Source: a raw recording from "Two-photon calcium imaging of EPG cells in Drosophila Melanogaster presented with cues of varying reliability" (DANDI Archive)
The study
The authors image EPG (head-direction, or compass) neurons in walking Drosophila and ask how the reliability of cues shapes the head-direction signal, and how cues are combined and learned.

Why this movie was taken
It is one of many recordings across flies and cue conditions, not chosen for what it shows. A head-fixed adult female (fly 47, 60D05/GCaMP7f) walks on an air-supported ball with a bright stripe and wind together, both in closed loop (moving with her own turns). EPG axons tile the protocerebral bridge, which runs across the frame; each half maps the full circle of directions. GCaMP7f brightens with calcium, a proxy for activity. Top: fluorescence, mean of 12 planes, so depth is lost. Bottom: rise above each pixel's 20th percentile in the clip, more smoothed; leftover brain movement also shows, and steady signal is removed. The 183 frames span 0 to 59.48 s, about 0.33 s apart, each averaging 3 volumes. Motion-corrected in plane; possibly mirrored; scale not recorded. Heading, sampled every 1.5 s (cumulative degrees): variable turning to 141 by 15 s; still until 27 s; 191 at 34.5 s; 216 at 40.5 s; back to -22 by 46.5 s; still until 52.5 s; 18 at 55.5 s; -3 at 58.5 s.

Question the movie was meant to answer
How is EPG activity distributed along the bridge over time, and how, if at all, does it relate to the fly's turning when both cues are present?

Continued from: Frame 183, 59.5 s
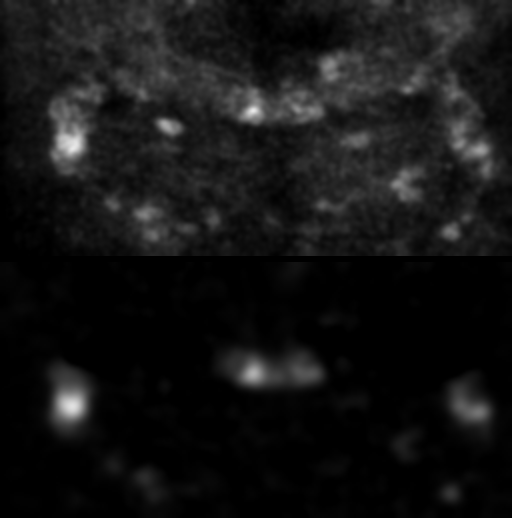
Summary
EPG neurons represent heading as a bump of activity, shown once in each half of the protocerebral bridge. In other work, recurrent excitation and inhibition sustain it, PEN neurons shift it during turns, and ring neurons anchor it to cues. Here GCaMP7f first marked a bump split across the map's edge, at both inner ends and outer tips. Both copies moved forward together by 2.6 s as heading rose, paused for about four seconds while heading stayed near 83 degrees, then jumped at 7.5 s with the next rise and slid on to 8.5 s. The same mid-bridge groups then stayed active, including while the fly stood still from 15 to 27 s. A small forward lean at 30.4 s, a backward lean at 31.0 s and a return by 32.4 s followed heading up, down and up again. A large fall in heading then accompanied backward steps and slides from 41.5 to 46.1 s, returning the bump to the edge. It held there through a second standstill, moved forward in two parts at 54.3 and 55.2 to 55.6 s and returned by 56.2 s, ending nearly as it began. The bump faded while she stood still and brightened again when turning resumed at about 29 s. The ring mechanisms are inferred; only EPG calcium was imaged.

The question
Largely answered for this clip. EPG activity forms one bump per half of the bridge, usually spanning several glomeruli and splitting between inner and outer ends when it crosses the map's edge (0, 45.4 and 59.5 s). The two copies move together. Bump position follows cumulative heading closely (correlation about 0.97 over the 40 heading samples), trailing by a few tenths of a second, part of which is calcium kinetics and averaging. Rising heading goes with forward movement and falling heading with backward movement. The bump persists without turning, at different places for different headings (23.5 and 53.6 s), so it reports direction. Tracking was not proportional: headings from about 130 to 216 degrees spanned only about 35 degrees of the map, and between 7.5 and 9 s the bump moved on forward while heading fell by 44 degrees. Heading samples 1.5 s apart hide the exact timing, and one two-cue clip cannot separate stripe, wind and self-motion.

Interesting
The compass may map heading unevenly. Mid-bridge groups barely changed while heading went from 141 to 216 degrees, yet headings near 130 gave the same bump place at 9 and 31.5 s, and the bump later returned to its starting pattern near -3. That repeat favours a fixed, compressed map over drift. In a stripe-only recording of the same fly, the unevenness ran the other way, with a small turn moving the bump far. Cue anchoring or learned ring-neuron synapses could compress some directions and stretch others. Confidence is moderate to low; decode bump phase per glomerulus against full-rate heading over many rotations, then repeat with single cues.

The bump is brightest when she turns and fades by a fifth to a third during each standstill, then recovers, so bleaching does not explain it. In other work EPG amplitude rises with turning speed [PMC5440168]. Confidence is moderate; forward walking was not reported here, so compare bump amplitude with turning and walking speeds at matched headings. Weaker activity at the map's edge is clear in only one half, where the outer end stays dim; the other half's tip is among the brightest patches in the clip, so glomerulus-to-glomerulus differences in expression or sampling are more likely than a weaker bump.

The C-shaped spot below the bridge follows one group, the second glomerulus from the nearby outer tip, smoothed by about 1.5 s of decay (correlation about 0.97). The same spot is active in the fly's stripe-only recording. It is probably an EPG cell body or neurite with slow calcium clearance. That it is active and paired with that group is fairly certain; its identity is not. Trace it in the separate planes or label single EPGs, then compare decay times.

